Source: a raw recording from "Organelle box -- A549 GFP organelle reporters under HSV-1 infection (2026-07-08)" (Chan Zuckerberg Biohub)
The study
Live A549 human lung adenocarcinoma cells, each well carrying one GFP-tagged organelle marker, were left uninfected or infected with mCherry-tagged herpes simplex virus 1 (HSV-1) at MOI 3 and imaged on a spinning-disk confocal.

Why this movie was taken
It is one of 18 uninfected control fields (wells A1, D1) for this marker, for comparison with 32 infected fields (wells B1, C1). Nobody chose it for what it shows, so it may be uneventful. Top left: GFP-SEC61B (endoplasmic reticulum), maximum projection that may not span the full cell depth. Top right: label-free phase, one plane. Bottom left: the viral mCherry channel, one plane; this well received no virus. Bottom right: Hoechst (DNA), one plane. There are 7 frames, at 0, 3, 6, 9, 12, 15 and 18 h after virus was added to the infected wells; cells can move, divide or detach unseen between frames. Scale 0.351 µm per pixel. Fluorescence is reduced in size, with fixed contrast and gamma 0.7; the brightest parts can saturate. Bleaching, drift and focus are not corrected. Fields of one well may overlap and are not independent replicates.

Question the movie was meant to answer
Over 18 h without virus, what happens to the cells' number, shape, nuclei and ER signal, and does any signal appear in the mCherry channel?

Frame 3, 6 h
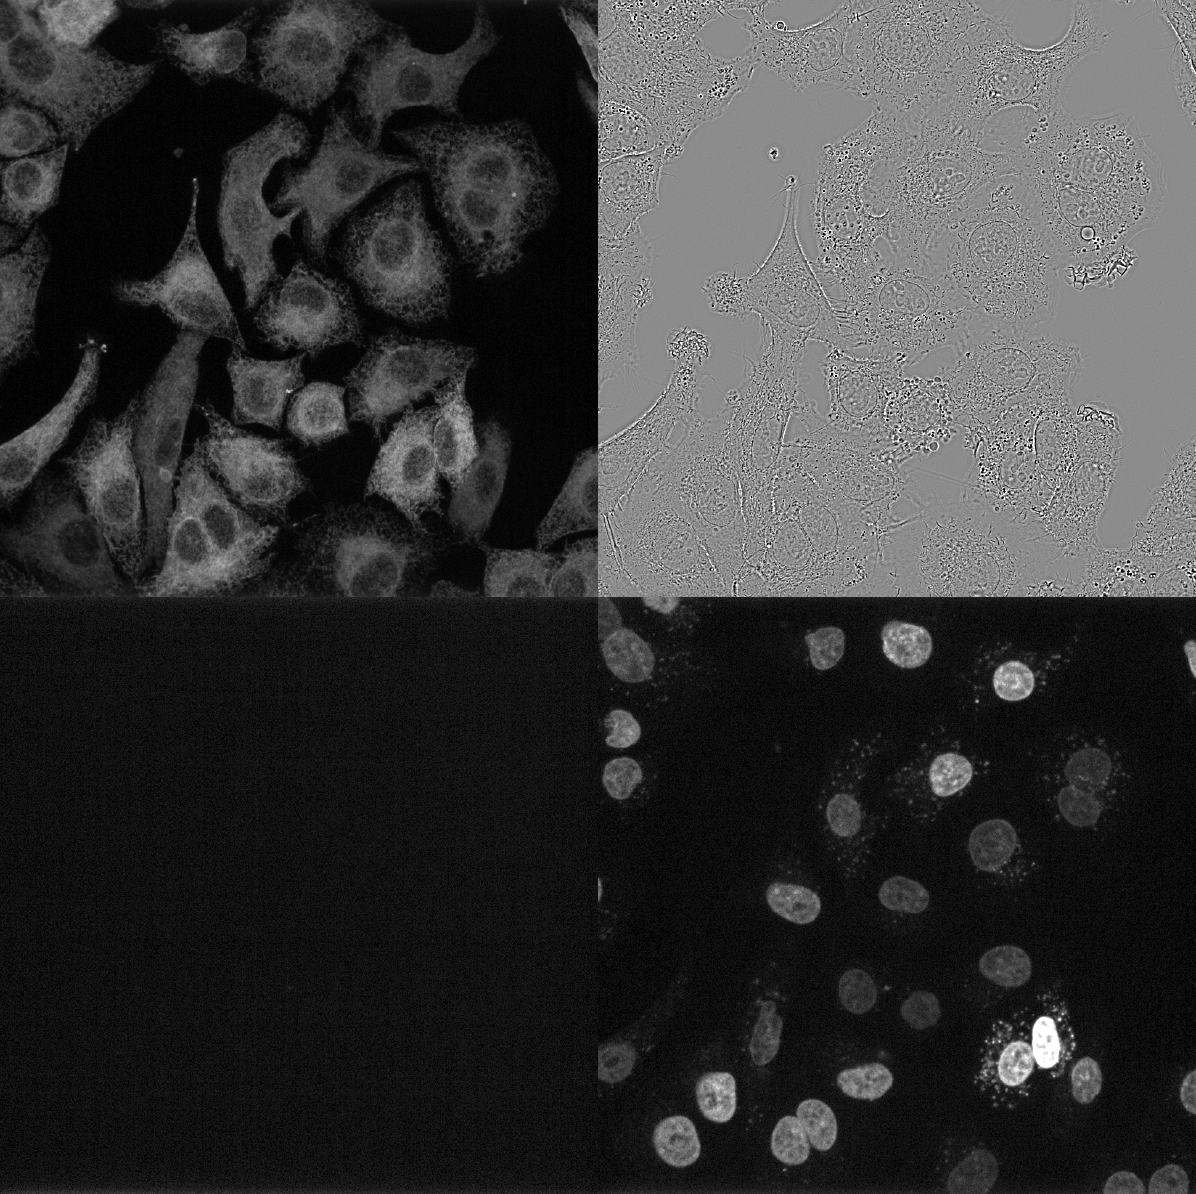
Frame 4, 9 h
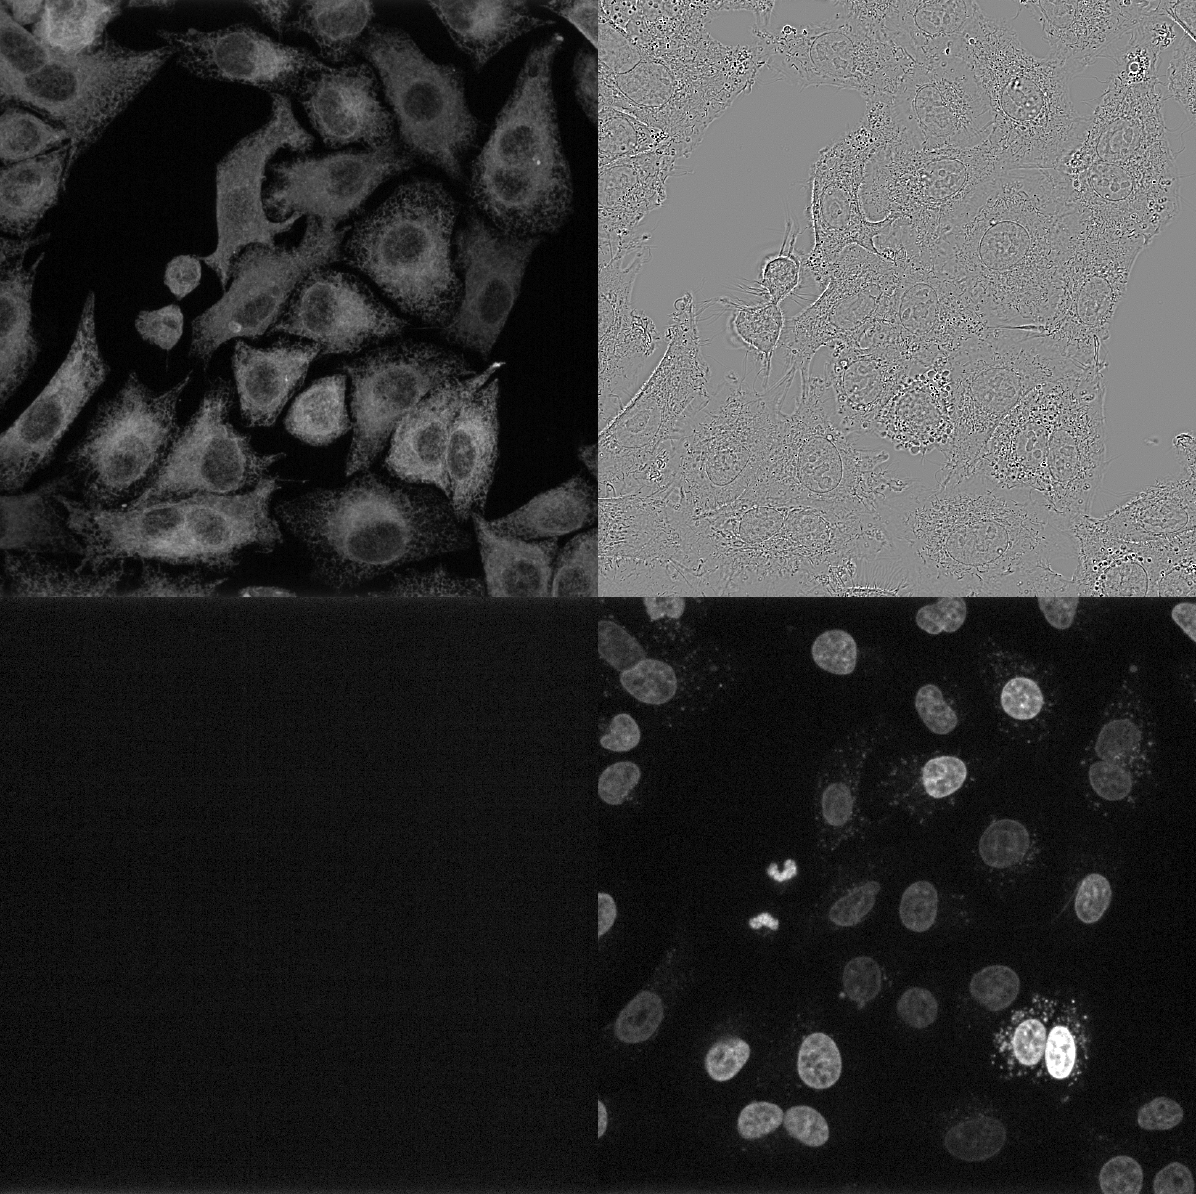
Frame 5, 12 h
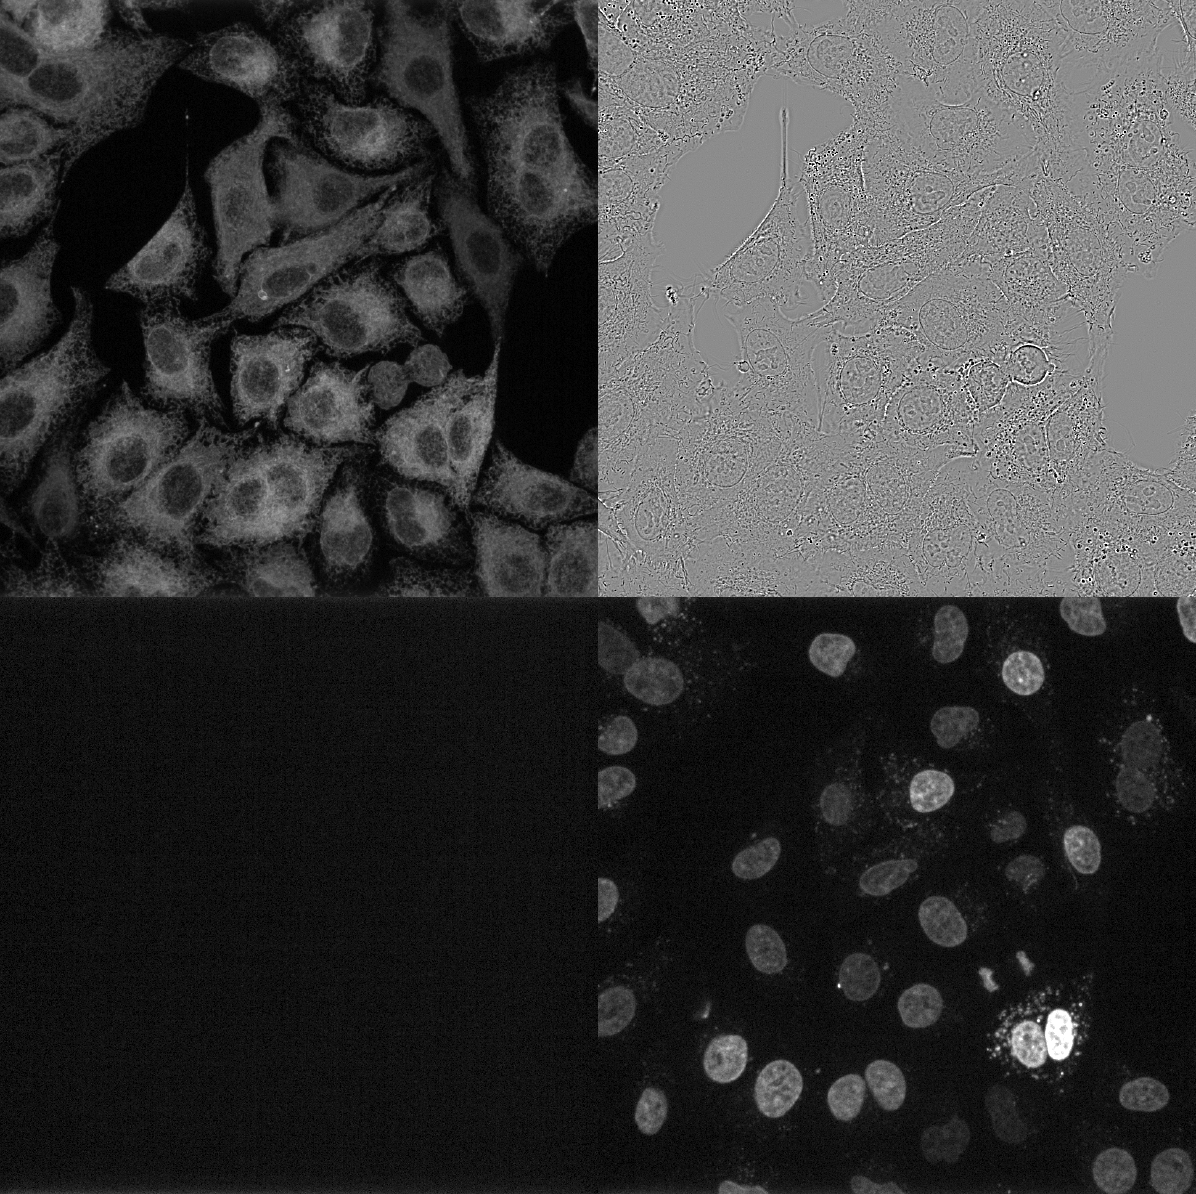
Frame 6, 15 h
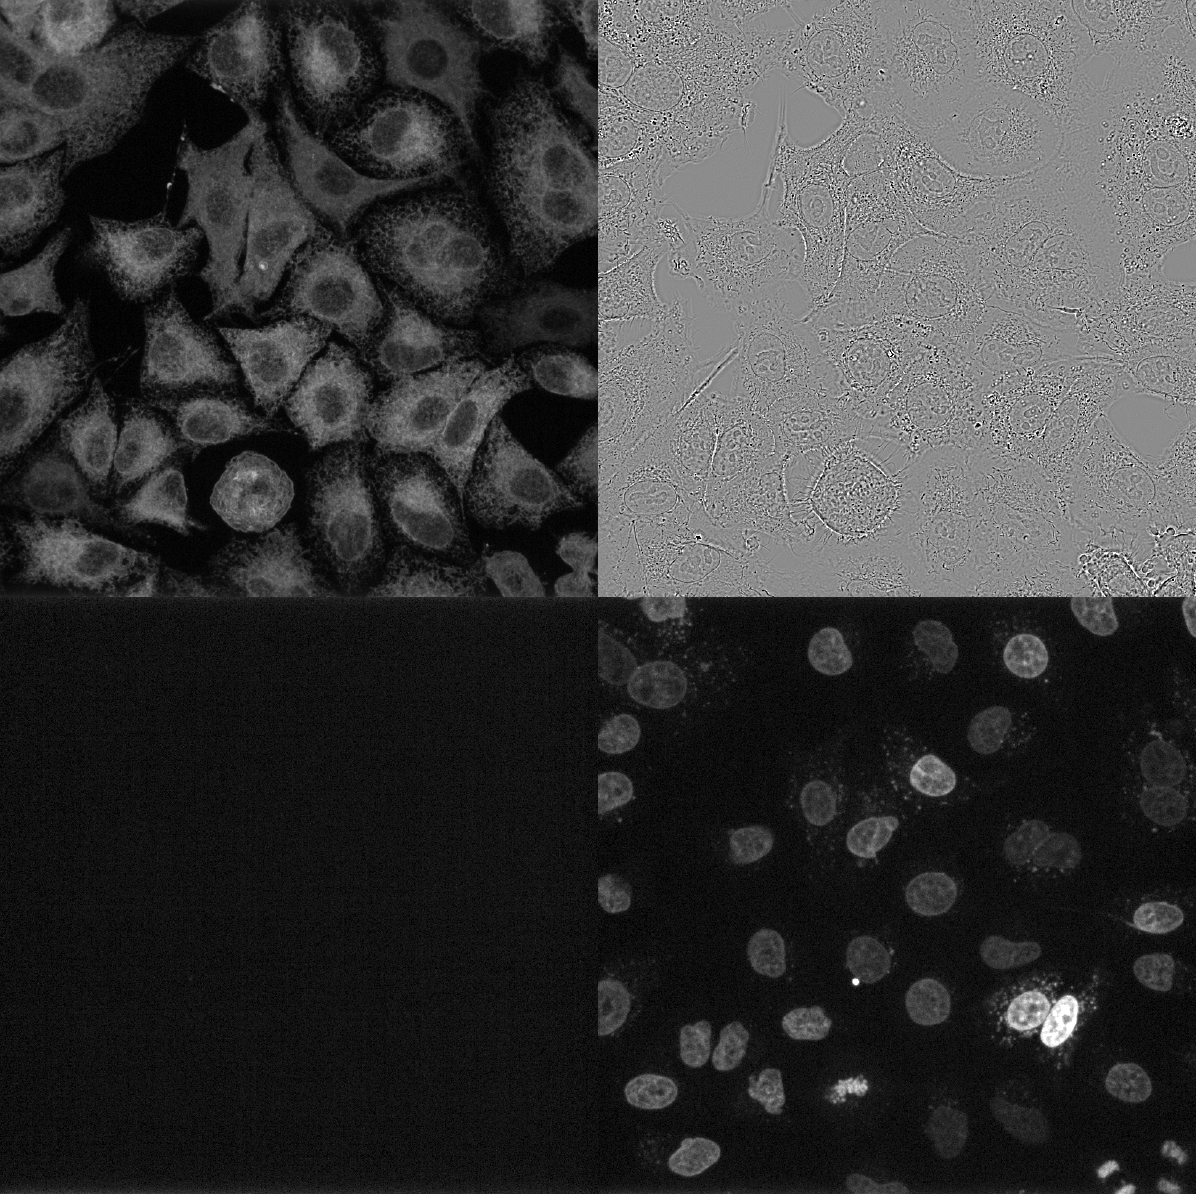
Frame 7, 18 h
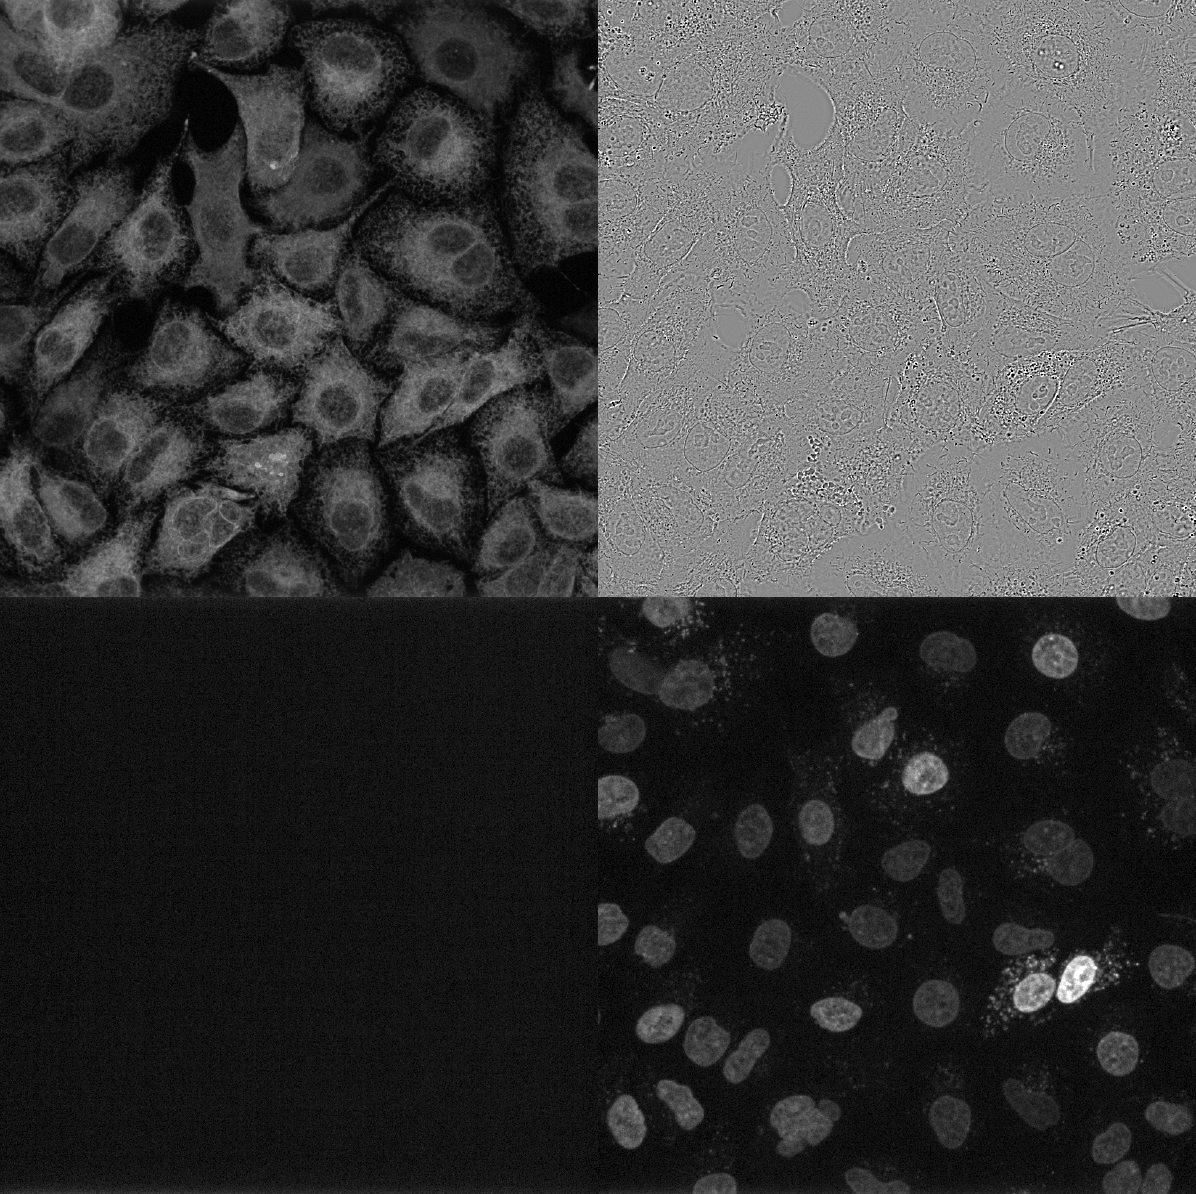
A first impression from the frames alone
A probable binucleate-to-mitosis-to-compartmented-nucleus sequence, with each chromatin compartment rimmed by ER membrane. Frames show a binucleate cell at 12 h, a large round cell with a ragged chromatin plate and no nuclear rims at about the same place at 15 h, and at 18 h a cell with a nucleus divided into about four compartments outlined by SEC61B. Established knowledge: envelope re-forms around chromosome groups that fail to gather into one mass, as after multipolar division or slippage. Inference: both nuclei of one cell entered a shared mitosis and the result was a multi-compartment nucleus instead of two balanced daughters. It would be a spontaneous, virus-free route to an abnormal nucleus, and so a confounder for nuclear changes scored in infected wells.

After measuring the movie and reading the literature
Two-nucleus cell divides, perhaps leaving an empty daughter
In one event in uninfected lung cancer cells, a two-nucleus cell probably entered one large mitosis, and 3 h later a cell with a nucleus split into four or five membrane-rimmed compartments stood nearby, beside a cell in which no nucleus could be seen.

What is missing comes first. Mitotic exit was not imaged, Hoechst is one plane, and the DNA estimate does not show whether one cell kept all the chromatin. This is one event in one of four control fields.

A549 cells sometimes fail cytokinesis and carry two nuclei. One such cell is followed from 0 to 12 h. At 15 h a large round mitotic cell lies at the same place, with a ragged plate, a loose chromosome group and no nuclear rims. At 18 h a spread cell about 20 µm away holds a nucleus of four to five compartments, each bounded by SEC61B and outlined in phase. These three sights are confirmed.

Their link is inferred. The round cell is 27.7 µm across, larger than 7 of 7 other mitotic cells with usable outlines; five single-plate ones are 21.1-21.8 µm, but two multi-cluster ones reach 23.5 and 25.4 µm. As a sphere it is about 2.2 times the single-plate volume, as expected if a binucleate cell rounded up. Neighbours are matched by elimination: two bright mononucleate cells fit four dimmer nuclei at 15 h, and six other neighbours are matched at 18 h. Matching is not tracking.

The first reader missed the cell beside it at 18 h. It is spread and full of ER, has bright SEC61B patches like those of the round cell, and shows no nucleus in Hoechst or phase; a tapering ER strand lies between the two. Its strongest Hoechst patch is 0.012, in the range of ordinary cytoplasm, against at least 0.049 in 30 of 30 segmented nuclei. A search for a dark spot in its ER found less shadow than in 13 of 14 nucleated positions. In 28 control frames it ranked first for nucleus-free ER area, narrowly. My reading is that a furrow left the chromatin on one side. Against it: the compartmented nucleus has 375 Hoechst units, where 489 is expected for all and 244 for half, and many ordinary nuclei in other fields cast no GFP shadow. The cause is untested.

Could the imaging have made this? The projection can hide a nuclear shadow under bright ER, and the single Hoechst plane can miss a nucleus, so the empty cell could be produced this way. The compartments could not easily be: three channels agree.

Field_A_1_8 has a flower-shaped, ER-compartmented nucleus, multi-cluster mitoses, and an anaphase that ends binucleate. Mitotic ER patches are seen in other mitotic cells. Infected nuclei show peripheral rims instead, so the confounder claim is weak.

The record has no paper. Unequal multipolar segregation with nullisomic daughters (PMC2289843) and fragmented nuclei after failed separation (PMC9957731) are known. What is left as new is one probable anucleate sister. The archive's GFP and phase stacks could test it.

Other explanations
Rivals overlap and do not sum to one. 1. The sister has a nucleus outside the single Hoechst plane: 20%. For: one plane; Hoechst of the compartmented nucleus midway between half and all; 1 of 14 nucleated positions also lacked a clear GFP shadow. Against: 30 of 30 segmented nuclei are well above it, though nuclei out of plane would not be in that count; phase shows none. 2. Multipolar or slippage exit without cytokinesis, the nucleus-free cell being an unrelated cell or fragment: 20%. For: loose second chromosome group at 15 h; dark granules beside the pair in phase at 18 h. Against: no unmatched neighbour; ER spike between the two. 3. The compartmented nucleus belongs to a migrated neighbour, chiefly the irregular nucleus at (169,493) in frame 6: 12%. Against: Hoechst 221 fits the irregular 215 nucleus at (82,506) in frame 7, though that needs about 31 µm of movement. 4. The round cell came from the large mononucleate cell at (178,491), and the binucleate cell became two mononucleate cells without mitosis: 10%. Against: round-cell size. 5. Infection or display artefact: under 3%; no virus was added, and GFP, Hoechst and phase agree on the compartments.

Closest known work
Nearest: PMC2289843 (opened, passages): multipolar mitoses of cancer cells give very unequal DNA, with nullisomy for the studied chromosomes in at least one daughter in 31-92% by class. Same: uneven segregation in cancer-cell mitoses. Differs: no passage matched for an anucleate daughter; no ER marker. PMC9957731 (opened, passages): live imaging of polyploid giant cancer cells; restitution multipolar endomitosis gives fragmented nuclei after chromosomes fail to separate. Same: fragmented nucleus, and synchronised paired nuclei. Differs: ovarian cancer organoids; no anucleate sister in the passages. PMC3208627 (opened, passages): tetraploid cells often divide multipolarly, depending on p53. PMC13325660 (opened, passages): spontaneous multipolar mitosis about 1-2% in MCF10A. PMC5355243 (opened, no match for anucleate; abstract read): binucleated intermediates divide bipolarly or multipolarly. PMC6721694 (opened, passages): heat-induced polyploid cells divide multipolarly. PMC5797227 (opened, no match for anucleate; abstract read): monopolar cytokinesis, a mechanism lead only. Left as new: one probable anucleate sister with its SEC61B-labelled ER, beside an ER-compartmented nucleus.

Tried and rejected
Hoechst as a ploidy test: staining varies several-fold between cells and is one plane, so the proposed 4N versus 8N test fails; the retention estimate came out near the midpoint and does not support full retention. First GFP nuclear/ring test: known nuclei spanned 0.77-2.27, so not usable, and the candidate's 1.39 lay inside that range. Second GFP test, a search for the darkest spot: works in main frame 7 (13 of 14), but plain nuclear shadow contrast is poor elsewhere: 2 of 14 nuclei at frame 7, and 22 of 62 in three other controls, show no shadow at their centre. So absence of a shadow is weak evidence by itself. Automatic listing of mitoses: swamped by interphase nuclei (451 objects); replaced by hand-picked cells with radial edge fits, dropping two of ten whose fits did not follow the outline. Threshold areas failed for several crowded cells. Confounder claim: late infected nuclei in 2 of 2 infected movies show peripheral Hoechst rims, not compartments, but lobed nuclei exist at 0 h in field_B_1_10; no scoring was done.

